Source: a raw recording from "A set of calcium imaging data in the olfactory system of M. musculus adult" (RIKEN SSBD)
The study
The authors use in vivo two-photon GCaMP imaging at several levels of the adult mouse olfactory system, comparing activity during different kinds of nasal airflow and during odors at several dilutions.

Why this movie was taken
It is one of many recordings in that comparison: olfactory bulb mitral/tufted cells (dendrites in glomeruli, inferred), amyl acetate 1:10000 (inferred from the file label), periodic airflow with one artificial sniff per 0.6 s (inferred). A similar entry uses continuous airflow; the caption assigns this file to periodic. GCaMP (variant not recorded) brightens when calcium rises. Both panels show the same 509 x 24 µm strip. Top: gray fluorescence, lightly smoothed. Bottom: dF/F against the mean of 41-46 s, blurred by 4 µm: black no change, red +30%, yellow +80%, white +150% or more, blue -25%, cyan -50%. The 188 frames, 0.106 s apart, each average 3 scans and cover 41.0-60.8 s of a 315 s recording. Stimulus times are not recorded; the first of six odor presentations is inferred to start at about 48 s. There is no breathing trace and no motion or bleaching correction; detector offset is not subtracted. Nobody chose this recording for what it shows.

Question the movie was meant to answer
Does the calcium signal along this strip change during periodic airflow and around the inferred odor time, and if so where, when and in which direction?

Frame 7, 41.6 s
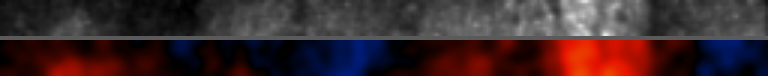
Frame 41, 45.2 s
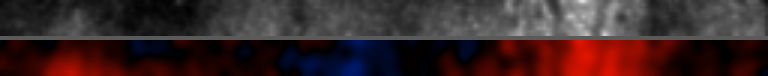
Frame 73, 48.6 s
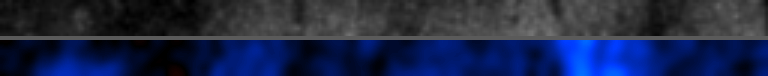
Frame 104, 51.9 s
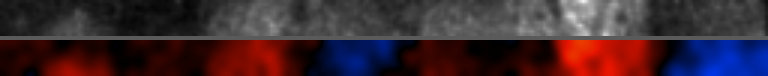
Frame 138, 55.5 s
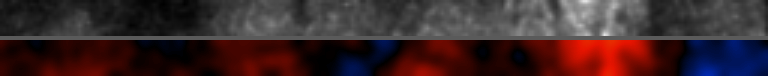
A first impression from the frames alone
Odor clips the sniff-driven peaks but does not deepen the troughs or shift the phase. Seen: the rises due near 48.8 and 49.5 s stop just below the mean, while the troughs between and after them stay near the usual 20-25% below it, and the next full rise at 50.0-50.1 s is on schedule. Inference: the sniff-driven part of the signal is scaled down, as expected from weaker sensory input, presynaptic inhibition or weaker airflow during odor. Sustained postsynaptic inhibition might also lower the trough, but calcium may already be at its floor there, and the missing offset subtraction limits this argument.

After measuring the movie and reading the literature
Odor halves the sniff rhythm of one domain
In one recording, during two artificial sniffs around the inferred odor time, one olfactory bulb domain that odor did not brighten kept its sniff rhythm at under half size, as if the whole wave had been turned down rather than cut off at the top.

The tests that could identify the cause could not be run: there are no blanks, no pressure trace, no sensory input image, and only the first of six presentations. What follows describes one domain, two sniffs and one recording.

In this strip the domains brighten once per artificial sniff, every 0.599 s. Around the inferred odor time three regions brighten strongly. The domain with the largest rhythm does the reverse: 2 of 2 odor sniffs, and 0 of the other 31 detected peaks, stay below 0.30, where odor-free peaks average 0.434. Averaging three scans at unlucky phases would give no less than 0.411; spill adds light, and motion and saturation do not explain it. The excerpt could not create the drop, but it does prevent a test of repetition.

The wave is scaled rather than clipped. A single gain of 0.405 about the odor-free trough fits at noise level, better than a ceiling or subtraction (rms 0.013 against 0.031-0.053). The claim that troughs do not deepen fails at matching phase: they are 12% lower than normal, outside all 16 comparison sets. Most of that is expected from a smaller falling wave, yet all three trough frames still lie slightly under the prediction, and a whole-cycle fit puts the trough inside its normal range. A small sustained fall is neither shown nor excluded. A 20 ms delay, mainly in the first sniff, means unchanged timing is also unproven.

Under continuous airflow the same domain does not fall during odor, though its neighbours respond comparably. This speaks against sustained inhibition as the main cause and for an effect on phasic drive, by inference. It is not clean: direct excitation or spill could mask inhibition, and another domain, G2, does fall slightly there. G2 and G1 also lose rhythm during periodic sniffs, to 0.32 and 0.72, and for G2 scaling is not clearly better than clipping. Three of three non-responding domains dropping together also leaves weaker airflow open.

The nearest paper opened, PMC8059884, ties suppressed M/T calcium to reduced glutamate but under anesthesia finds calcium suppression more often than glutamate suppression. PMC8578712 finds that suppression survives GABA-B block. Odor suppression of M/T glomeruli is therefore known; only the within-sniff scaling of an air-driven rhythm was not found in the passages read, and the probable source paper was unavailable. This is a modest new case of a known kind.

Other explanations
Exclusive shares of cause, rough: reduced afferent drive (presynaptic or receptor-level) 30%; sniff-timed or shunting inhibition 30%; airflow/valve effect 20%; sustained postsynaptic inhibition 15%; artefact or other 5%.
Airflow/valve. For: 3 of 3 non-responding domains fall together and recover together. Against: gains differ (0.44, 0.32, 0.72), but nonlinear airflow sensitivity could do that. Decisive test (blank, pressure) cannot be run.
Sustained inhibition. For: small extra trough fall; G2 fall in movie 53. Against: bright domain does not fall in movie 53; subtraction fits poorly.
Presynaptic GABA-B. Against: published M/T suppression persists under GABA-B block and disappears with APV+NBQX, favouring circuit inhibition.
Reduced glutamate. For: abstract of PMC8059884. Against, same paper: under anesthesia calcium suppression was found more often than glutamate suppression, 72/3840 vs 27/3840.
Artefact. Spill adds light and cannot lower peaks; core pixel intercept +0.007, slope 0.44; displacement at most 0.6 px; no saturation here.

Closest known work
Nearest: PMC8059884 (opened, passages only): inhalation-linked glutamate and calcium in M/T glomeruli, with odor suppression. Same: glomerular suppression under inhalation. Differs: no separation of gain from floor for an air-driven rhythm in the passages read.
PMC8578712 (opened, passages): GABA-B changes gain and not timing of inhalation-linked glutamate; suppressed M/T calcium persists under its block. Differs: drug, not odor acting on an air rhythm.
PMC6597857 (opened, passages): artificial inhalation; odor suppression in 8/93 mitral and 5/240 tufted cell-odor pairs at 0.25 Hz; cites more at 2 Hz.
PMC11908152 (opened, passages): odor-suppressed M/T glomeruli, interglomerular inhibition.
PMC7378796, PMC13116878, PMC7335155, PMC3610170, all opened, passages: sniff locking, airflow-driven basal activity, receptor antagonism, sniff-linked M/T imaging; none of the passages shows this scaling.
Left as new: only the scaling shape within single sniffs of one air-driven domain, and its absence as a steady fall under continuous flow.

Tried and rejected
Ceiling, subtraction, rectified subtraction and gain about zero fit the bright domain worse than gain about its trough; for G2 they are not separated decisively. Raw trough minima depend on sampling phase and were replaced by phase-matched frames. Trough vs previous peak (r 0.31) and decay fits did not fix an indicator floor. My first draft's predicted troughs of 0.171 and 0.169 used a floor from the same frames, so were circular and are withdrawn; the test with the floor fixed from free frames is in a check. Unlucky sampling rejected: modelled peaks at any sampling phase are 0.411-0.444. Spill, motion and saturation rejected as the cause. Source search failed.

